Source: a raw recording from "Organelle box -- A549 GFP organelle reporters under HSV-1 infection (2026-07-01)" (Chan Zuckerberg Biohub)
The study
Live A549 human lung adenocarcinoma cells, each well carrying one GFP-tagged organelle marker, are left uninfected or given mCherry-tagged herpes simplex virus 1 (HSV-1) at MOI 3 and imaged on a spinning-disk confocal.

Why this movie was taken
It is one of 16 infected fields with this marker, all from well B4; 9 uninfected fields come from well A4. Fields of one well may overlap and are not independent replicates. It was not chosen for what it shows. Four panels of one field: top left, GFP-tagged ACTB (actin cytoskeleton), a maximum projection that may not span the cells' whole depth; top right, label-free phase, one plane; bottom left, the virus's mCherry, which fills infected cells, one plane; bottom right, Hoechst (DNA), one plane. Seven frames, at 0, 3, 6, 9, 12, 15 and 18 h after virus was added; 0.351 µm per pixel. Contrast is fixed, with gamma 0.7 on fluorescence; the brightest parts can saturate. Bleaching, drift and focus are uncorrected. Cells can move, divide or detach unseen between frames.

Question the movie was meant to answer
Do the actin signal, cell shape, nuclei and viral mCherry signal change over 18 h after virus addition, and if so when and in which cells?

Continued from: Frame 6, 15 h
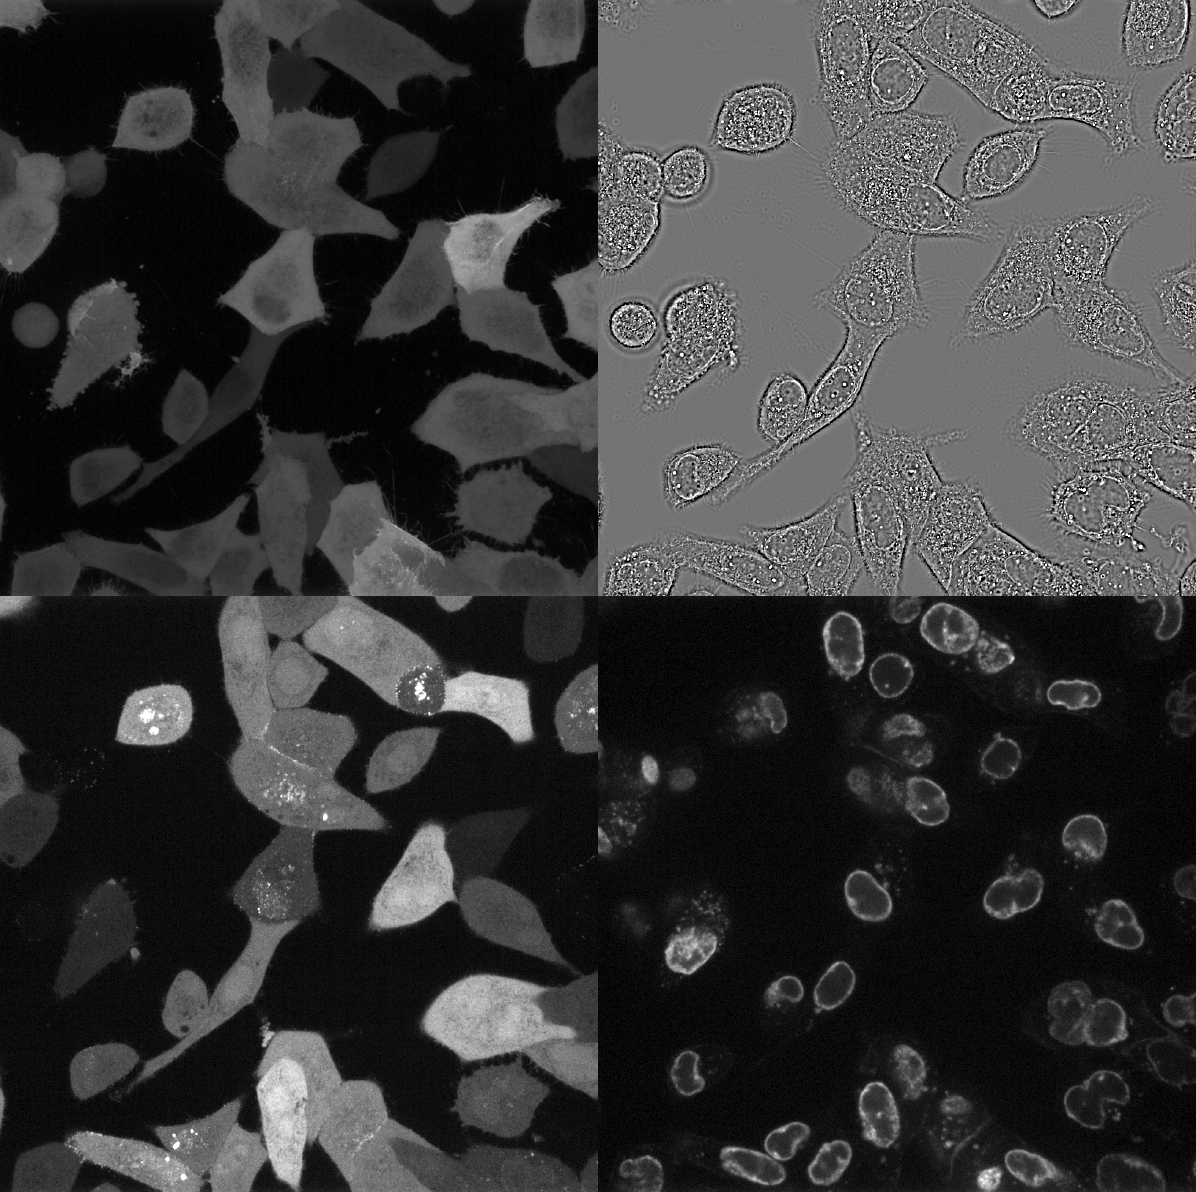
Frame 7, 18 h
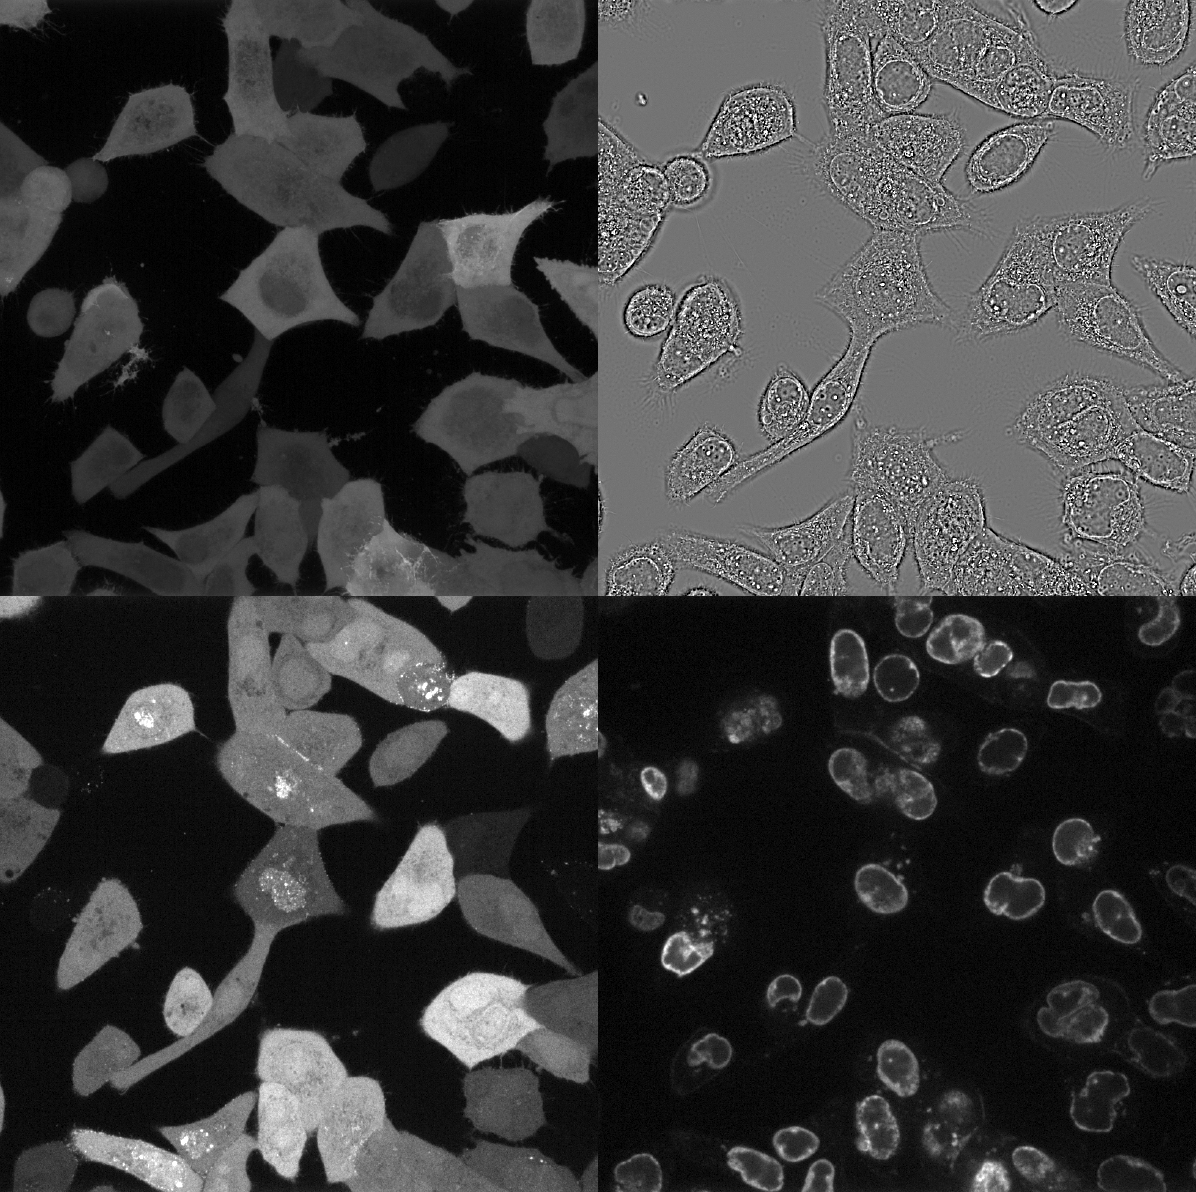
Infection is moving into a late stage without destroying the cells. The left ragged cell gains much more mCherry, smooths its margin and replaces its fuller chromatin with a Hoechst rim around dark areas, so its infection was probably delayed. The small cell beside the spindle also brightens sharply.

mCherry is sorting differently between cells. In the central two-nucleus cell, scattered puncta converge between the nuclei, fitting transport toward a centrosomal or Golgi region, while the border signal persists. Its even mCherry and ACTB-GFP still fit fusion. In the cell below, puncta crowd more densely over the nucleus, where capsids could be assembling. Several others show brighter diffuse mCherry over their nuclei.

The three lower cells approach similar mCherry levels but keep unequal ACTB-GFP, favouring separate expression over fusion there.

Most cells remain adherent, though far from the closed sheet of uninfected fields, and actin shape still tracks infection poorly: the bright ACTB-GFP cell, with mCherry faint and no higher than at 15 h, stays spread despite its hollow nucleus.

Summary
HSV-1 takes over the nucleus to express its genes and copy its DNA, while the host cell's actin cortex and adhesions set its shape. At 0 h the A549 cells formed a flat, partly confluent sheet without detectable mCherry. By 3 h some had retracted, and by 6 h contacts had broken, with many cells rounded, spindle-shaped or blebbing; cell cover fell from 84% at 0 h to 43% at 9 h. Viral mCherry first became detectable at 6 h, strongly in one cell and faintly in several, and reached most cells by 9 h. Meanwhile, Hoechst shifted from textured, filled nuclei to thin rims around dark interiors, as expected when replication compartments displace host chromatin (PMC6832731). From 12 h many rounded cells spread again even as mCherry rose, but cover recovered only to 46–48%. By 15–18 h several cells had gathered mCherry into puncta beside or over nuclei or along a border, possibly sites of virion assembly or transport. Most cells were still attached at 18 h, and a delayed cell at the left was still gaining mCherry.

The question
Yes, all four change. Shape and ACTB-GFP organisation change first (3–6 h), in many cells including mCherry-negative ones; retraction is greatest at 9 h and rounding partly reverses at 12–18 h. mCherry appears at 6 h, reaches most cells at 9 h and rises unevenly to 18 h. Hoechst rims are present in some nuclei at 6 h, spread at 9 h and dominate by 15–18 h, broadly with mCherry but not in proportion. Three uninfected fields from well A4 do the opposite: cells divide and close the sheet (98–100% cover by 18 h), keep filled nuclei and show no rise in mCherry. Two other infected fields retract on the same schedule. The changes therefore belong to the infected well, but each condition is one well and no mock inoculum is shown, so virus, inoculum and well effects are not fully separable. Three-hour gaps, cell movement and focus limit single-cell tracking. Hoechst dims in uninfected nuclei too, by about 30–50% over 18 h, so bleaching or dye loss explains part of the dimming but not the hollow rims.

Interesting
1. Cells collapse before most show mCherry, then many respread while infected. Uninfected fields never collapse, which argues against a general imaging stress and for a response to entry, early viral genes or the inoculum. The sequence is certain, the cause is not. HSV-1 is known to remodel actin through its US3 kinase (PMC13431605), but nothing here reports it. Compare mock inoculum and UV-inactivated virus.

2. The bright ACTB-GFP cell has a hollow nucleus by 9 h yet stays faint in mCherry at 18 h. Viral replication may be separating from reporter output, or the reporter may be lost or silenced. Moderate confidence in the mismatch, low in the mechanism. Stain for ICP8 and a late viral protein, label new DNA with EdC, and repeat with a replication inhibitor.

3. A central cell acquires two nuclei within one nearly even mCherry pool between 12 and 15 h, as a bright cell dims by about a quarter and its dim neighbour rises about tenfold; its puncta converge between the nuclei by 18 h. This suggests fusion followed by microtubule transport to a shared Golgi or centrosome region. Moderate confidence in mixing, low in the transport, since overlap is possible. Test with a membrane marker, faster z-stacks, Golgi and capsid labels, and nocodazole.

